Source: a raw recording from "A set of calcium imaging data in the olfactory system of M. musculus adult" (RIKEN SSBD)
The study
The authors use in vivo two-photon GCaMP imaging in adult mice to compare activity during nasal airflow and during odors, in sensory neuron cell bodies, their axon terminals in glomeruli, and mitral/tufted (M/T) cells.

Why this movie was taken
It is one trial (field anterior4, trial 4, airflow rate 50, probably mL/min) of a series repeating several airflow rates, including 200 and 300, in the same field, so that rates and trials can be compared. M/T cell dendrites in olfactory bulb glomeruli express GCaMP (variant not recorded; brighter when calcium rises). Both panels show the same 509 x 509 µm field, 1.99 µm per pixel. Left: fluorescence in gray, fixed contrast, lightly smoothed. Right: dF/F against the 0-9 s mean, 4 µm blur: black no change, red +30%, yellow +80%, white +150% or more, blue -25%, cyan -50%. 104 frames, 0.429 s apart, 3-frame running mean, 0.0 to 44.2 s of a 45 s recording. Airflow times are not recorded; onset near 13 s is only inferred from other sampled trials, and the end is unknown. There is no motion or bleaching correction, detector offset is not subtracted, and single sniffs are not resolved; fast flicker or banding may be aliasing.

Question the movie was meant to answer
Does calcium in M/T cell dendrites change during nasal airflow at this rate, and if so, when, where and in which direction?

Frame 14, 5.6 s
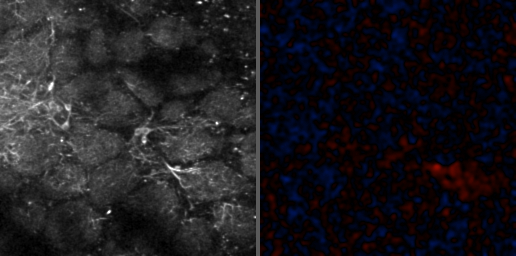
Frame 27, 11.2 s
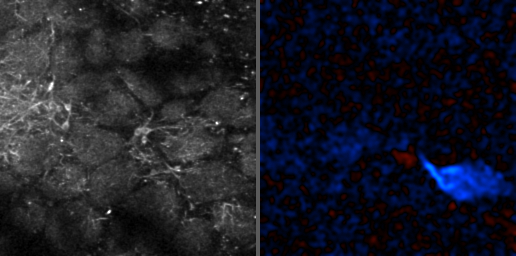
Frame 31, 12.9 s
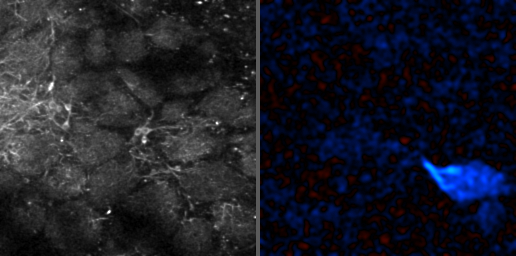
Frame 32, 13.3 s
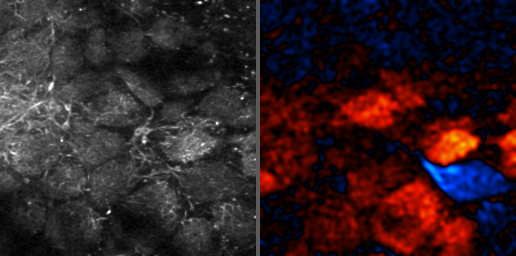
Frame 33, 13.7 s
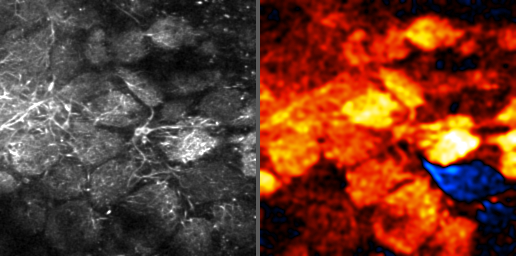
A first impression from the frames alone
A dendrite leaves a raised state and stays low for over 30 s, through the shared activation. Seen: trunk and tuft are raised from about 3.9 to 7.3 s, fall at 8.6-10.3 s, and the thick process never recovers. Its tuft lifts only to about -7% at 14.2 s while the neighbour exceeds +150%. Intrinsic bursting is established for tufted cells in slices (PMC8664379), but a pause this long that survives strong input to its neighbours is not explained by the background. An intrinsic low state, sustained inhibition or absent sensory input are inferences. The 0-9 s baseline contains the raised episode, so the depth is exaggerated.

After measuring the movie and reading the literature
A dendrite's spontaneous activity fades before airflow
In one of six recordings of the same patch of mouse brain, one smell-processing unit that had been active on its own went quiet about five seconds before the response to air in the nose and recovered only in part; it showed no clear excitation by the air in any recording and dropped strongly in the two where it was active when the air came.

What is missing comes first: airflow times, voltage, a z-stack and the source paper. The pre-airflow stop was seen in 1 of 6 movies, in one glomerulus.

In trial 4 a forked dendrite and its tuft lose calcium signal from 7.2-8.1 s, about five seconds before the airflow response. Trunk brightness goes from 70 to 37 and the tuft from 52 to 34. The eight most negative tiles of the field all lie there, and surrounding fine structure is unchanged, so focus or motion is unlikely. The fall is in the gray panel; the dF/F baseline only exaggerates what follows. Other places also show spontaneous falls, up to -38% in 50_1, so the event is large but not unique in kind.

The first reading needs three corrections. The process was already raised at the start. It recovers in part: tuft brightness regains about a third and trunk a fifth of the loss by 38-44 s; tuft texture recovers more, about half. And its lift during airflow is probably light from neighbours: dark gaps rise equally, while tuft texture does not grow in 6 of 6 movies. Five responding regions grow 1.8- to 4.1-fold in all six, and an added 20% signal would have shown. One value goes against this: trunk gain of 1.18 in 200_2.

So the silence need not 'survive' strong input; there is no clear sign that this glomerulus was excited. Across rate-50 trials 1-4 the trunk starts at 95, 36, 50 and 70. When clearly raised at airflow onset it dropped strongly, 2 of 2 trials: tuft texture changed by -0.55 in trial 1 and -0.33 in trial 3. In the other four movies the change is negative but small, and tuft changes in trial 4 and 200_2 are within ordinary fluctuation. Suppression by airflow in trial 4 itself is therefore not demonstrated.

The likeliest account is slowly varying ongoing activity that happened to stop, followed by slow partial return. Whether cells stopped spiking, were inhibited or lost input is untested. Trial 1 stays low beyond the probable airflow end, which leaves room for a slow memory; trial 3's return and the graded levels speak against two fixed states.

Fluctuating baselines and suppression by clean-air inhalation are reported in PMC6597857, the nearest paper opened; glomerulus-specific fluctuating basal activity is in PMC13116878. What is left as new is this one instance. It is useful mainly as a warning: a baseline containing an active episode can make a spontaneous stop look like a long airflow-linked decrease.

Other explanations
1. Intrinsic bistability or a long pause of the cell(s), about 15%. For: fast fall in the tuft, long low periods. Against: levels look graded, trials 3 and 4 rise gradually. Untested: voltage.
2. Loss of a slow input (neuromodulation, brain state or glomerulus-specific sensory drive), about 17%. For: trunk and whole tuft fall together; basal glomerular activity depends on cholinergic and sensory drive (PMC13116878). Against: the rest of the field does not fall, which speaks only against a global cause.
3. Focus, motion, bleaching or display, about 3%. Against: checks. Not excluded: local depth change.
4. Weak airflow excitation masked by suppression, about 5%. For: trunk gain 1.18 in 200_2. Against: tuft gain 0.76-0.98 in 6 of 6.

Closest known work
NEAREST, PMC6597857 (opened in passages): GCaMP6f in M/T cells of anesthetized mice. Same: baseline of single cells could fluctuate over a trial; detecting suppression depended on baseline; clean-air inhalation alone could suppress (21 of 231 superficial tufted, 2 of 89 mitral cells). Differs: somata, single inhalations, no low period of tens of seconds in the passages read. Left as new: only this instance, a trunk and tuft of one glomerulus falling together before airflow with slow partial return.
PMC13116878 (opened in passages): glomerulus-specific basal activity with ongoing fluctuations, alike within a glomerulus. Differs: awake, FRET indicator, map stable over days.
PMC8982644 (opened in passages): mitral cells in rat slices alternate bursts and silent periods. Differs: slice, durations not compared.
PMC3778317 (opened in passages): basal-forebrain stimulation raises M/T firing for 2-35 s. Similar time scale; stimulated, not spontaneous.
PMC7244196 (opened in passages): glomerulus-specific infra-slow rhythms, accessory bulb. Differs: other bulb, periodic.
PMC8664379 (opened in passages): slice tufted-cell circuit, spontaneous bursts; no long pauses in the passages read.
PMC3166066 (not opened; abstract opening only): source of spontaneous activity in rat bulb.

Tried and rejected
Motion, focus and saturation of the trunk; field-wide change or bleaching; tuft excitation at 14.2 s.
Leading glomerulus as positive control: failed, as 35-62% of its pixels saturate and its gain is 0.72 in 50_1; replaced by five mostly unsaturated responding regions, 1.8-4.1 in 6 of 6.
Trunk mask with the bright spot at (177,168), which has its own timing: replaced.
Two discrete levels: not supported.
PROCESSING. dF/F uses a 0-9 s mean that contains the raised episode, so it deepens the later blue, but the fall is present in the gray panel without that baseline. The 3-frame mean blurs timing by about 0.4 s and cannot create a fall lasting several seconds. The texture scale is set by trials 1 and 2, so its 0 and 1 are arbitrary. The six movies are trials of one field, not independent animals.

